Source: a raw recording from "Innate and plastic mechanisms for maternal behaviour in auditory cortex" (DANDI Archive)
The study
The authors image calcium in excitatory or inhibitory neurons of the auditory cortex of female mice while playing tones, recorded pup distress calls and calls morphed in tempo. Virgins can learn to retrieve pups while co-housed with a mother and litter; the study asks how much cortical sensitivity to calls is innate and how experience and oxytocin shape it.

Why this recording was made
It is one of many, a baseline from a pup-naive virgin C57BL/6 female before co-housing, for comparison with later sessions. In vivo two-photon imaging of excitatory neurons; a cell brightens as calcium rises with firing (indicator not named). One grey panel. Prototypical calls (most common interval between syllables) and non-prototypical calls were played; the session name suggests j8a and j5a (prototypical) and j1a (non-prototypical). Sound times are not stored, so brightening cannot be tied to a call. The clip is an excerpt, raw frames 535-768 of 1220, 232 frames over 59.14 s (about 0.26 s apart), with a 3-frame (0.8 s) running mean, light smoothing and fixed contrast. No motion or bleaching correction; orientation and scale unknown. It was not chosen for its content and may be uneventful.

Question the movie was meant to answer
Which excitatory neurons, if any, change in brightness during a session of pup calls in a naive female, when, and how strongly?

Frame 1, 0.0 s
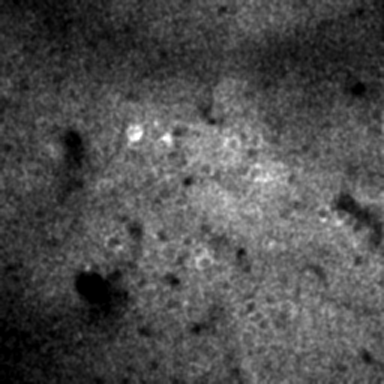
The excitatory neurons of this naive virgin's auditory cortex, mostly pyramidal cells, carry a calcium indicator in a mesh of equally labelled dendrites and axons. When one fires, calcium enters through voltage-gated channels and the indicator brightens; pumps and exchangers then clear it over roughly a second, so brief bursts last only a few frames and single spikes may go unseen. Sound reaches these cells through the auditory thalamus and local recurrent connections, while inhibitory neurons, unlabelled here, limit how many respond. The experiment asks which cells pup calls recruit before any maternal experience.

At this moment most of the population looks quiet or only weakly active. Many somata appear as faint rings around dark centres, as expected when indicator fills the cytoplasm but is kept out of the nucleus, and they barely exceed the diffuse neuropil signal. Blood vessels, which hold no indicator, leave the large dark gaps and probably many of the small ones. Two neighbouring cells stand out, one round and filled across its centre, the other smaller and angular. They may be firing, or may simply hold excess indicator, which in stressed cells enters the nucleus; only a rise and fall over time would separate these.

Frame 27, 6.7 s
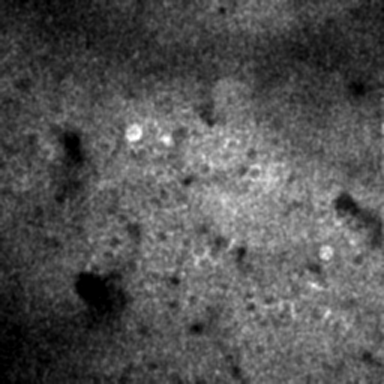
A few sparse elements become active while the population as a whole stays quiet. The clearest is a soma below the vessel on the far side of the field. It glows very faintly around 1.3 s, sinks back into the neuropil, then rises steeply from about 6.1 s and by 6.7 s stands out as a filled disc, with short bright segments nearby. A burst of spikes would raise calcium this fast. The faint ring-shaped somata around it flicker no more than photon noise allows, so a change of focus explains its rise less well; its decay, or the lack of one, will help decide.

A second neuron, an irregular body with a thin process at the edge of the broad shadowed band, brightens modestly around 2.3–2.8 s and is back near its resting level by about 3.5 s, probably after a smaller burst.

A compact spot smaller than a soma lights up by 2.3 s, peaks near 2.8 s and is gone by about 5 s; another appears only around 4.4 s. These are probably brief calcium rises in dendrites crossing the plane, though spots this small could also drift through focus.

The two prominent cells hold nearly steady throughout, so high indicator or resting calcium explains them better than discrete bursts.

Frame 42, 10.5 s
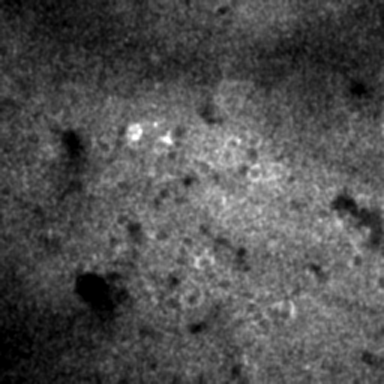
The soma below the vessel completes what looks like a calcium transient, the clearest sign so far of a single neuron firing. It brightens further to a peak near 7.2–7.4 s, roughly three times its resting signal, falls to half of that rise within about 0.8 s, is faint at 8.7 s and merges with the neuropil between about 9.2 and 10 s. The neighbouring vessel and ring-shaped somata show no matching change, so this sequence favours a burst over a focus shift. Calcium entry probably stopped soon after the peak, leaving pumps and exchangers to clear it. Its low resting signal also argues against overloaded indicator.

The short bright segments nearby persist to 7.2 s but are gone by 7.9 s, before the soma. They rise and fall together and may be parts of one dendrite, whose high surface-to-volume ratio speeds clearance, but nothing links them to this cell.

The two prominent cells stay bright, and the small spot between them, perhaps a process, keeps wavering around the same level rather than switching on. Most other somata show no comparable transient, so activity remains sparse.

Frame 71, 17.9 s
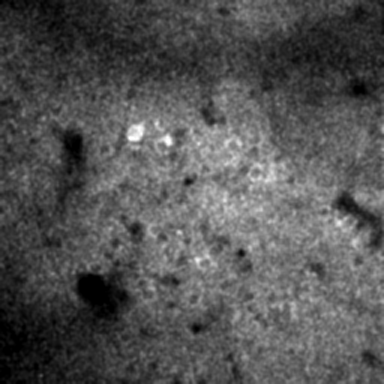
A second neuron or dendrite, the irregular body at the edge of the broad shadowed band, probably fires a clear burst here; the band is likely the shadow of a surface vessel. The body, inconspicuous at 10.5 s, brightens from about 11.3 s with a thin process, is strongest at 11.8–12.3 s and has lost half of its rise by about 13 s. It then lingers, with a slight second rise near 14.3 s, stays faint to 15.4 s and is lost in the neuropil by 17.9 s. A fast rise with a tail lasting seconds fits a burst followed by calcium clearance, and the small hump suggests a few further spikes on the way down.

Brain movement could also have brought a bright process briefly into focus, but the tissue barely shifts sideways and the body fades gradually at one site. Ring-shaped somata and the small spot beside the angular bright cell sharpen and fade meanwhile, but each does so independently and no more than photon noise would produce, so they give no evidence of a shift in depth. The round bright cell stays steady, and most other somata show no clear transient.

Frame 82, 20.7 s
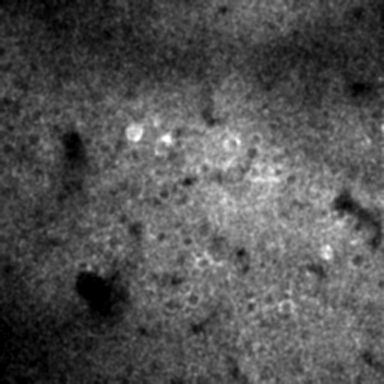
The diffuse web of axons and dendrites brightens across the whole field, and then a single soma begins a new calcium rise. From about 17.4 s the neuropil signal climbs to roughly 8% above its usual level at 18.4 s, and subsides over the next two seconds. In visual cortex such neuropil signals reflect the pooled activity of many axons and dendrites and are coherent over wide areas [PMC5519560], so a weak, widespread input or many cells firing a little would fit. A change in illumination would look similar, and no soma makes a large rise at that moment.

Below the vessel on the far side, the soma that fired earlier turns on again. A faint disc is present at its exact site by 19.7–20.2 s and is clearly bright by 20.7 s, so the same cell has very probably become active twice; its decay has yet to be seen.

Ring-shaped somata elsewhere sharpen and fade independently, within what photon noise allows. The two prominent cells remain bright, and large somatic rises are still sparse.

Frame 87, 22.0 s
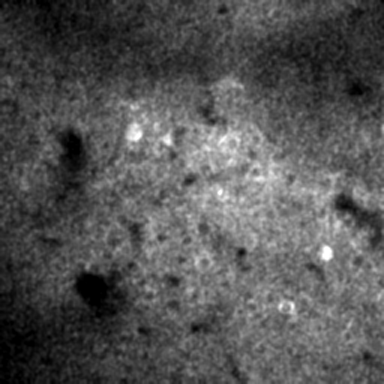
The cell body below the far-side vessel continues its calcium rise, probably because it keeps firing. It brightens at a fixed position from 20.7 s to about 21.8 s, where it reaches about three times its resting signal, then is still high at 22.0 s. Calcium entry is probably still matching or outpacing clearance, as in a train of spikes, although slow indicator kinetics or display saturation could also flatten the peak. The clear, compact shape confirms a soma.

A ring-shaped soma lower in the field also brightens from about 21 s, modestly, and is at its strongest by 22.0 s. A small calcium rise with indicator confined to the cytoplasm around the nucleus would look like this. A short strip near the centre, probably a dendrite, brightens at about 21.2 s and has faded by 21.8 s, when a tiny spot shows mid-field.

The neuropil is rising slightly again at the same time, so these small changes may share a weak input, although a slight change of depth cannot be ruled out for any one of them. Large somatic rises remain sparse.

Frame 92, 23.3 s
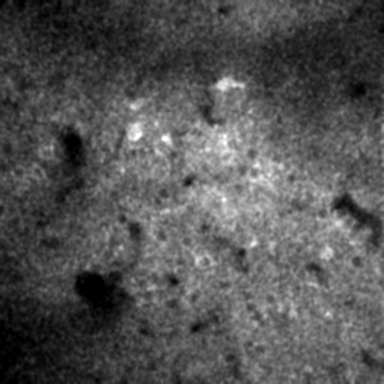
The irregular neuron or dendrite at the edge of the shadowed band probably fires again while the soma below the far-side vessel starts to shut down. The irregular body, faint at 22.0 s, is bright by 22.3 s, strongest around 22.5–22.8 s and somewhat dimmer at 23.3 s. Its site and shape match the 11.8 s event, so one cell has probably been active again. Its thin process shows at 22.3–22.8 s, just when the angular bright cell also displays a process, and both then vanish. The vessel gaps stand out most strongly at this moment too, so a small depth shift is possible and may have exaggerated the onset; the neuropil also peaks then, at about 7% above its usual level. The body outlasting the processes favours a real calcium rise.

The far-side soma dips slightly after 22.0 s, holds most of its signal to 23.0 s, then drops to a fainter disc at 23.3 s, as expected if spiking tailed off and clearance took over. The lower ring-shaped soma fades by 23.0 s, ending what was probably a small transient. The two active cells peak at different times, which argues against one shared, field-wide burst of spikes.

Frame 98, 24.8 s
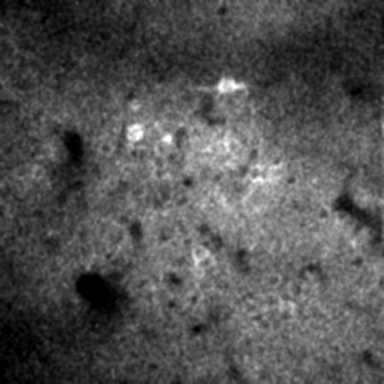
The irregular neuron or dendrite at the edge of the shadowed band probably fires again, before its previous calcium load has fully cleared. It dims progressively from 23.3 s to its lowest at 24.3 s, still above its resting level, then rebounds by 24.6 s and is very bright at 24.8 s, with thin processes extending from both sides. A fresh burst would refill the cytoplasm this fast, and repeated activity at one site makes this the most active element so far. Ring-shaped somata and vessel gaps around it change no more than photon noise would produce, so calcium explains the dip and rebound better than movement through the plane.

The far-side soma falls sharply to 23.8 s, shows one weak flicker at 24.1–24.6 s, perhaps a few late spikes, and is close to the neuropil by 24.8 s. The neuropil itself is about 5% brighter during that flicker, so part of it may be shared background.

A mid-field spot, perhaps a dendrite, lasts only from 23.8 to 24.3 s. Short bright strips around adjoining somata right of centre strengthen, but cannot be separated from noise or a small local signal.

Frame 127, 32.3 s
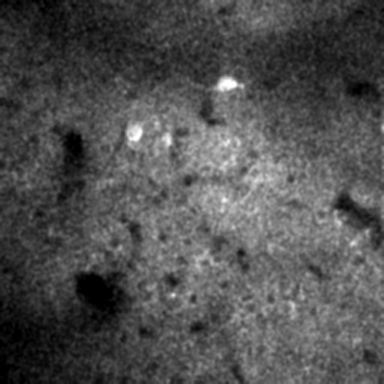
Two neurons are active here: the irregular cell keeps firing in pulses, and a second neuron near the centre lights up briefly with its dendrites. The central neuron, unremarkable at 24.8 s, shows from 25.1 s as an angular body beside a small vessel, with a thick straight process running away on the vessel's other side. Body and process are brightest together at 25.3–25.9 s and gone by about 26.6 s. A short burst invading the dendrites would fill both at once; the surrounding rings and vessels do not change with it, so focus explains it less well.

The irregular cell's calcium never returns to rest, but it is not constant. It peaks near 25.3, 27.9, 30.5 and 32.5 s, with clear dips near 26.9 and 29.4 s, as if bursts recurred every two to three seconds before clearance finished. Its compact body with tapering processes favours a soma; its peaks saturate the display.

Other brief events are smaller: a pair of short segments near the far-side soma at 26.1 s, probably one dendrite since they lit together at 6.7 s too; a soma cut off by the field's edge, weakly, at about 31 s; and two dendritic segments near the centre at 30.7–31.5 s. No large rise spreads through the population.

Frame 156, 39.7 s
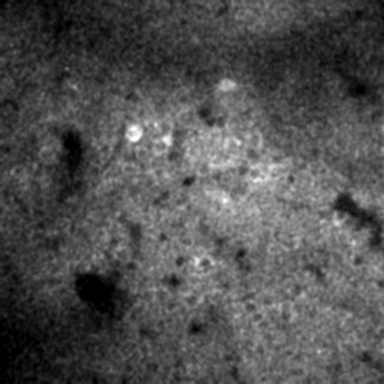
The irregular cell at the edge of the shadowed band comes down from its run of overlapping bursts, then fires at least twice more. Its soma dims from 33 s to a low at 34.3 s, is very bright from 35.3 to 36.4 s with processes on both sides, and falls until about 38.1 s. A smaller rebound peaks at 38.9 s, and it has dimmed again to a moderate level at 39.7 s. Each fall takes one or two seconds, as expected when calcium entry stops and clearance takes over, and each rebound at the same site implies renewed firing.

A branched or kinked dendrite near the centre lights up strongly from 32.8 to 33.8 s and is gone by 34.8 s. It joins the same two segments that glowed weakly around 31 s, so one dendrite has very probably been active twice, the second time more strongly. Surrounding rings do not change with it beyond noise, so a dendritic calcium rise is the better explanation. In motor cortex most dendritic calcium events coincide with activity of the whole cell [PMC6821494], so its parent soma, probably outside the plane, may have fired too. The rest of the population shows no coordinated rise.

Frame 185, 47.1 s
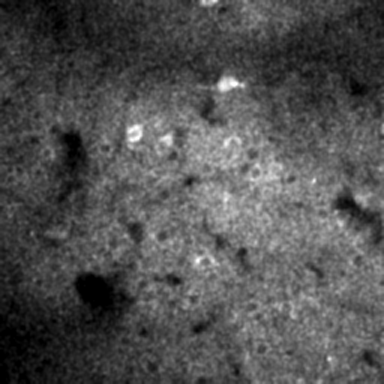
The irregular cell at the edge of the shadowed band keeps bursting, quiets for a few seconds, then fires strongly again. After a low at 40.5 s it rises sharply to a clear transient at 41.2 s, when its processes show, and loses half of that rise within about a second. The soma is dim by 42.2 s, weak at 43.5 s and lowest near 44.8 s, then climbs from 45.6 s and is very bright at 47.1 s, with processes on both sides. A neighbouring ring-shaped soma is similarly sharp at 41.0 and 43.5 s while this cell's brightness differs, so calcium explains the change better than focus.

The soma cut off by the field's edge, beyond the shadowed band, turns on abruptly at 47.1 s, far more brightly than in its weak event near 31 s. The irregular cell began to rise about a second earlier, so the two may share an input or simply overlap by chance. The round cell shows nothing beyond noise at that moment, which gives no reason to suspect a depth shift. The edge soma's decay will help decide.

A small spot beside the large vessel, perhaps a dendrite, shows only around 43.5 s. Most other somata show no clear transient, so activity remains sparse.

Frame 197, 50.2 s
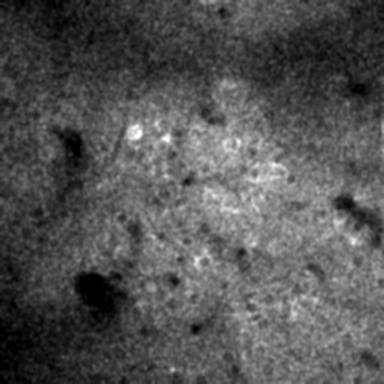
The irregular cell at the edge of the shadowed band ends its burst and clears its calcium, as does the soma cut off by the field's edge. The irregular cell stays bright through 48.1 s, dims by 48.6 s, is weaker at 49.2 s and close to the neuropil by 50.2 s. The edge soma peaks near 48.1–48.4 s and holds on longer, still bright at 49.2 s, then faint at 49.9 s. Two overlapping bursts with different starts and ends fit this better than a depth shift, but a shared input remains unproven.

A ring-shaped soma nearer the middle of the field brightens from 47.6 to 48.4 s, by about a third, and a straight process, probably a dendrite, appears beside it; both weaken by 48.6 s. The rise far exceeds that cell's usual fluctuation, so a brief calcium transient is likely. Two short segments farther away show together at 48.1 s, at the same pair of sites that lit at 6.7 and 26.1 s. They are probably parts of one dendrite, and the far-side soma beside them is quiet now, which weakens the idea that they belong to it.

Several cells are therefore active within about a second, yet most somata stay quiet. The neuropil begins to brighten by 50.2 s.

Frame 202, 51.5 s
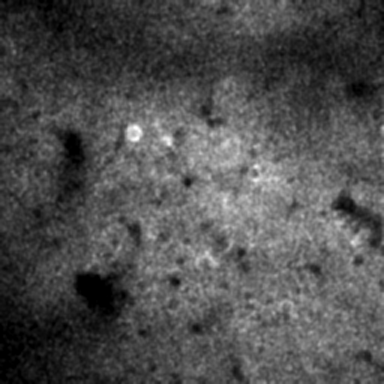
The large somatic bursts are over, and the main change is a brief brightening of the neuropil across the field. It peaks about 6% above its usual level near 50.4 s and is gone by 51.5 s. Pooled weak activity in many axons and dendrites could do this, as could a fluctuation in illumination, and no soma makes a large rise with it.

Ring-shaped somata near the centre and lower in the field appear to gain and lose parts of their outlines between 50.4 and 51.5 s. These changes are no larger than photon noise would produce and do not vary together, so they should not be read as firing or as a shift of the imaged depth.

The round bright cell looks more ring-like at 51.2–51.5 s, but its centre stays well above the surrounding neuropil and wavers only within noise. It therefore does seem to hold indicator across its centre, including, probably, the nucleus, which fits high expression better than a change of plane.

Thin segments, probably dendrites, appear at 50.9 s beside a mid-field vessel and farther down; one fades by 51.5 s. Brief local calcium rises are possible but weak. The irregular cell and edge soma show no new burst.

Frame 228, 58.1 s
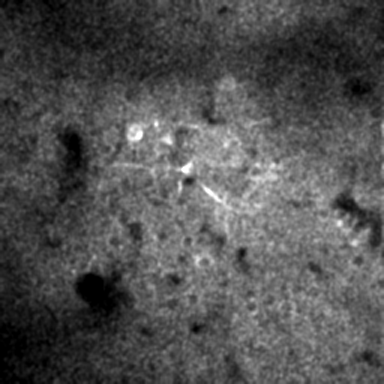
The neuron near the centre that lit briefly around 25.5 s probably fires again at the end of this interval, more strongly, flooding both its cell body and its dendrites with calcium. At 57.1 s nothing distinguishes it from the neuropil; it starts to rise by 57.6 s, and by 58.1 s the same angular body beside the small vessel is very bright, with thin processes running outward in several directions and the same thick, intensely bright process. In pyramidal cells, spikes travelling back into the dendrites open calcium channels there, which could light up so much of the arbor within a second; in visual cortex, deep-layer pyramidal cells show strongly coupled soma and dendrite signals [PMC6974354]. Small gaps in the processes are probably where they leave the plane. The same shape returning at one site, while vessels and ring-shaped somata keep their appearance, makes a focus change a poor explanation. Its decay is not yet seen.

The irregular cell at the edge of the shadowed band, quiet since about 50 s, also begins a weaker rise at 57.9–58.1 s. Until then the population stayed quiet, and the outlines of rings and of the small spot between the two prominent cells wavered only within noise. Activity remains sparse.

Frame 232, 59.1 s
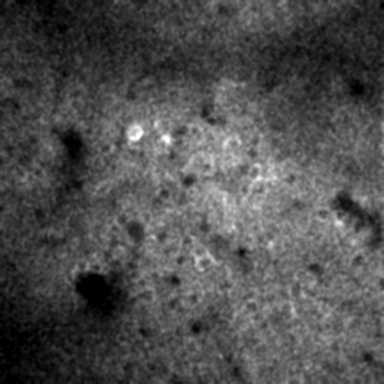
The central neuron's burst ends and calcium leaves its soma and dendrites together. Both stay bright through 58.4 s; the soma dims at 58.6 s while the thick process holds a moment longer, and only traces remain at 58.9 s before they are lost by 59.1 s. The soma loses half of its rise in about 0.5 s, a little faster than in its 25.6 s event or in the far-side soma after 7.4 s, where the fall took about 0.8 s. The running mean spreads any change over about three frames, so the exact speed is uncertain and a brief movement of the plane cannot be excluded. Still, other structures do not change with it, and the same cell has now lit twice in the same shape, so a short burst followed by clearance fits best.

The irregular cell reaches a modest peak near 58.4 s and fades again by 59.1 s, overlapping the central neuron's burst as it also did around 25.5 s. It fires so often that this may be chance.

Thin processes elsewhere fade too. The excerpt ends with sparse firing in a handful of neurons and no large rise across the population, and none of the events can be tied to a call.

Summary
Excitatory cortical neurons signal by spiking. Calcium enters through voltage-gated channels, the indicator brightens, and pumps and exchangers clear the calcium. In this naive virgin, most somata stayed quiet or below detection, with only a few showing probable bursts.

A soma below the far-side vessel rose from 6.1 s, peaked near 7.3 s and was lost by about 10 s. The same cell rose again from about 20 s, peaked at 21.8 s and was near the neuropil by 24.8 s. An irregular cell at the edge of the shadowed band was the most active: after a small rise at 2.6 s and a burst at 11.8 s, it fired in overlapping pulses from 22.3 to about 42 s, with peaks roughly two to three and a half seconds apart, burst again at 46–49 s and rose weakly at 58.4 s. A soma cut off by the field's edge rose weakly at 31 s and strongly at 47.1–49.4 s. A central neuron lit with its dendrites twice, at 25.1–26.4 s and 57.6–58.9 s. The diffuse neuropil brightened several percent across the field at times, most at 18.4 s (about 8%), without large rises in most somata.

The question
The movie answers this partly. The irregular cell and the far-side soma are the best candidates for active neurons, because their brightness rises and then decays over about one to several seconds at fixed sites. The frames at 0.0, 21.8, 25.3 and 58.1 s show the contrast: the far-side soma is bright only at 21.8 s, the irregular cell is very bright at 25.3 s, and the central neuron is bright at 25.3 and 58.1 s. The edge soma and the central neuron are also likely, each active twice at one site. The far-side soma and the irregular cell reach about three times their resting signal, the edge soma somewhat more and the central neuron about twice. These are minimum estimates because the display saturates at the peaks. Sideways movement was tiny, and vessels and ring-shaped somata varied mostly as photon noise would, so focus shifts explain these events poorly, except perhaps for some detail near 22.5 s. Quiet here does not mean lack of indicator: in another baseline recording of the same field, many more somata brightened, including ring-shaped ones nearly silent here. Without sound times, none of this shows that a call drove a cell.

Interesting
1. The irregular cell's calcium stays raised for about ten seconds from 24.6 s, but in pulses peaking near 25.3, 27.9, 30.5 and 32.5 s, then 35.3, 38.9 and 41.2 s. This could mean bursts locked to repeated sounds, recurrent drive, an internal rhythm or an unhealthy cell. I am confident that its calcium fluctuates, but not of the cause. Traces aligned to sounds and silence, then targeted electrical recording, would test this.

2. Several elements are active within about a second near 48 s: the irregular cell, the edge soma, a ring-shaped soma and a pair of dendritic segments. The irregular and central cells also overlap at both of the central neuron's events. They might share an input, but the irregular cell is active so often that chance is a real possibility, so confidence is low. Correlating all cells across the whole recording, against time-shifted controls, would test this.

3. A branched or kinked dendrite near the centre lights weakly at about 31 s and strongly at 32.8–33.8 s, without an identifiable active soma. It could be a local dendritic calcium event or a back-propagating spike from a soma outside the plane; in motor cortex most dendritic events coincide with whole-cell activity [PMC6821494]. A depth shift is less likely because the same dendrite returned while its surroundings did not change. Confidence in a dendritic calcium rise is moderate. Fast multi-plane imaging with a calcium-insensitive second label, tracing the dendrite to its soma, would separate these.

